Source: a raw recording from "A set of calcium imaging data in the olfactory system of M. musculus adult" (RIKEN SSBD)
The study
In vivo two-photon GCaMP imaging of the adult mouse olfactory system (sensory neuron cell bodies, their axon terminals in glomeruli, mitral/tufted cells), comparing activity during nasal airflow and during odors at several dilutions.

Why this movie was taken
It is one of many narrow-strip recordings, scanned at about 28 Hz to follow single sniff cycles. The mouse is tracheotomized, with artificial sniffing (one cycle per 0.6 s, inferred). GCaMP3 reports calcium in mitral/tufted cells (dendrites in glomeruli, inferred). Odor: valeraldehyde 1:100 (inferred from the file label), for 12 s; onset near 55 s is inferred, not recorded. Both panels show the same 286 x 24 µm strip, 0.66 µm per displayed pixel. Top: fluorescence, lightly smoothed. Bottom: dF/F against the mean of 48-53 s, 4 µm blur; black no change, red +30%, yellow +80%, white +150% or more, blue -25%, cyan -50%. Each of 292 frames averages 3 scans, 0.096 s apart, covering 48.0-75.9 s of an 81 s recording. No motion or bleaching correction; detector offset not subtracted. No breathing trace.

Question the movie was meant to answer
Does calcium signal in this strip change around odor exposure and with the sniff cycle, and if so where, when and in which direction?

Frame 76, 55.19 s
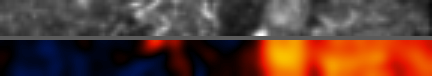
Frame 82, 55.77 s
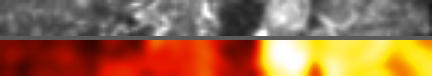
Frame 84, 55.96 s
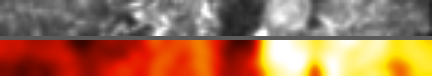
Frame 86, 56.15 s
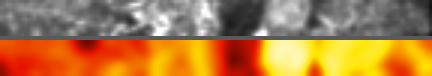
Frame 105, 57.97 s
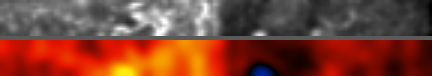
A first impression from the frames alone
The glomerular units driven first and hardest fall below baseline during odor, while late, weak neighbours keep following sniffs. The rounded territory and far-end neuropil peak near 140-150% and 120% above baseline. They then lose the response within a few sniffs and sit about 15-20% and 10% below baseline, with valeraldehyde presumably still present. The adjoining neuropil and first stretch peak at only about 60% and 40%, yet pulse on nearly every sniff until about 67 s. The strength ranking of the units therefore reverses within about 2.5 s (seen). Strong sensory drive is known to cause receptor adaptation or depolarization block of axons, and periglomerular cells can inhibit terminals. Which of these acts here is inference. The notes report the same sequence in three other trials of this strip.

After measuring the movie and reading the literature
Strongest odor responders fade while weaker neighbours keep pulsing
In four of four recordings of one strip of mouse olfactory bulb, the two patches that responded first and most strongly to a strong smell fell slightly below their resting signal within about 3 to 5 seconds, while two weaker neighbours kept pulsing with the sniffs, and after the presumed end of the smell only one of the two faded patches resumed strong pulsing.

What could not be tested comes first: no dilution series, terminal imaging, inhibitor, reference dye or stimulus trace is available, so the cause is open. Everything below comes from four movies of one strip, presumably in one mouse, with four units that I take to be different glomeruli (inference).

The observation holds in 4 of 4 movies. The round and far units rise first, 0.18 s or more before the others, and highest in dF/F. In absolute gray units far and the adjoining neuropil are nearly equal in the main movie, so the ranking of those two depends on dF/F. Within 1.5-3.6 s both early units fall beneath the two weaker ones, then below baseline: round by 11-17%, far by 7-9%, whichever baseline is used. From 60 to 67 s the weaker two still follow sniffs at 0.055-0.088, whereas round is at the level of the dark gap and far slightly above it.

Three measurements narrow the claim. The adjoining neuropil also loses 90-94% of its peak level; it keeps the pulses rather than the level. Round was barely sniff-locked before odor. A bright spot beside round dims too, and recovers separately from round in only two of four movies, so a depth change may contribute to the dip. It cannot explain the reversal, nor can averaging, blur or the time excerpt. Round's slow fluctuations do shrink three- to five-fold, which suggests lost activity.

After the presumed offset the far unit pulses at four to five times its pre-odor amplitude in 4 of 4 movies, in its original spatial pattern. Round stays below baseline, with a weak rhythm that may be spill from far.

I favour loss of sensory input in the most sensitive glomeruli (about 50%) over growing bulbar inhibition (about 35%): far's prompt return fits relief from overdrive, but round's failure to return fits either. The kind of result is known. The nearest paper opened shows that strongly responsive glomeruli adapt more at high concentration while weak ones are recruited, so that patterns change over sniffs. A habituation study instead found uniform loss, a minute later, and a study with repeated odor found stable terminal input. The likely direct precedent could not be opened, nor could the source paper. What may be new is the unequal recovery, seen in one unit of each kind.

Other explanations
1. Drive-dependent bulbar inhibition (periglomerular, short-axon, granule): for, sensitive M/T glomeruli respond less at high concentration, output adapts with stable input under repeated odor, and round stays low after odor; against, a check says its effect is not rapid adaptation, and far recovers at once. About 35%; may coexist with the first explanation, and these movies cannot separate them.
2. Focus change for the below-baseline part of round: for, the neighbouring bright spot dims to 0.71-0.81, no reference fluorophore, and spot and round are positively correlated after 60 s (r 0.27-0.55, 4/4); against, in movies 16 and 19 the spot recovers to 0.98 and 0.93 by 72-75 s while round stays at 0.69 and 0.76; in 18 and 20 the spot reaches only 0.83 and 0.79, so there it does not separate them. About 15% as main cause of the round dip; under 2% for the loss of the response or the reversal.
3. Odor delivery fading: about 5%; weak units still pulse to about 67 s and far rebounds only after that. No stimulus trace.
4. Display clipping: alters only the height of the round peak.

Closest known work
Nearest opened: PMC8059884. Same: higher concentration gives stronger adaptation of glutamate input in strongly responsive glomeruli and slow recruitment in weak ones, changing relative patterns over sniffs (Fig 4-5); M/T calcium follows (r 0.87-0.90). Differs: 2-4 s odors, mostly esters for the concentration tests; the passages read do not describe adapted glomeruli resuming pulses after offset.
PMC11908152 (opened): sensitive M/T glomeruli respond less at high concentration through inhibition, explicitly not rapid adaptation.
PMC8474650 (opened): output declines over repeated odors, terminal input stable.
PMC4585128 (opened): after 30 s odor, loss is uniform whatever the response strength, which goes against a strength-dependent rule; tested 1 min later.
PMC3610170 (opened): M/T calcium imaging including 1% valeraldehyde; passages read do not report the reversal.
PMC12236928 (opened): early glomeruli suppress later ones within a sniff, a different direction.
PMC6666444 (Lecoq et al. 2009, 'Peripheral adaptation codes for high odor concentration in glomeruli'): not openable; by title probably the direct precedent.
Left as possibly new: only the unequal recovery of two faded units after odor (one far unit, one round unit).

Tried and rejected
Bleaching, repeated frames, lateral drift and clipping as causes of the reversal. Baseline choice as cause of the dip: three alternatives keep it in 4/4. Peak map against dip map as a focus test: uninformative in round, since peak and baseline maps correlate at 0.83-0.86. Bright spot as focus proxy: separates from round in 2 of 4 movies only. My first wording that round is 'silent' after odor: withdrawn, a weak rhythm remains. A graded strength-to-loss rule within units: inconsistent. Pre-odor phase of round and first: too weak to read.
Processing: 3-scan averaging (0.096 s) samples the 0.6 s sniff about six times, so it cannot create the pulses or a seconds-long reversal, but limits onset order to 2-3 frames. The 4 um blur leaks far into the edge of round. The 48-75.9 s excerpt hides earlier baseline and later recovery. Unsubtracted offset compresses dF/F, so it makes dips and peaks look smaller and could alter amplitude ratios between units, not signs. One plane and no motion correction leave depth change open.

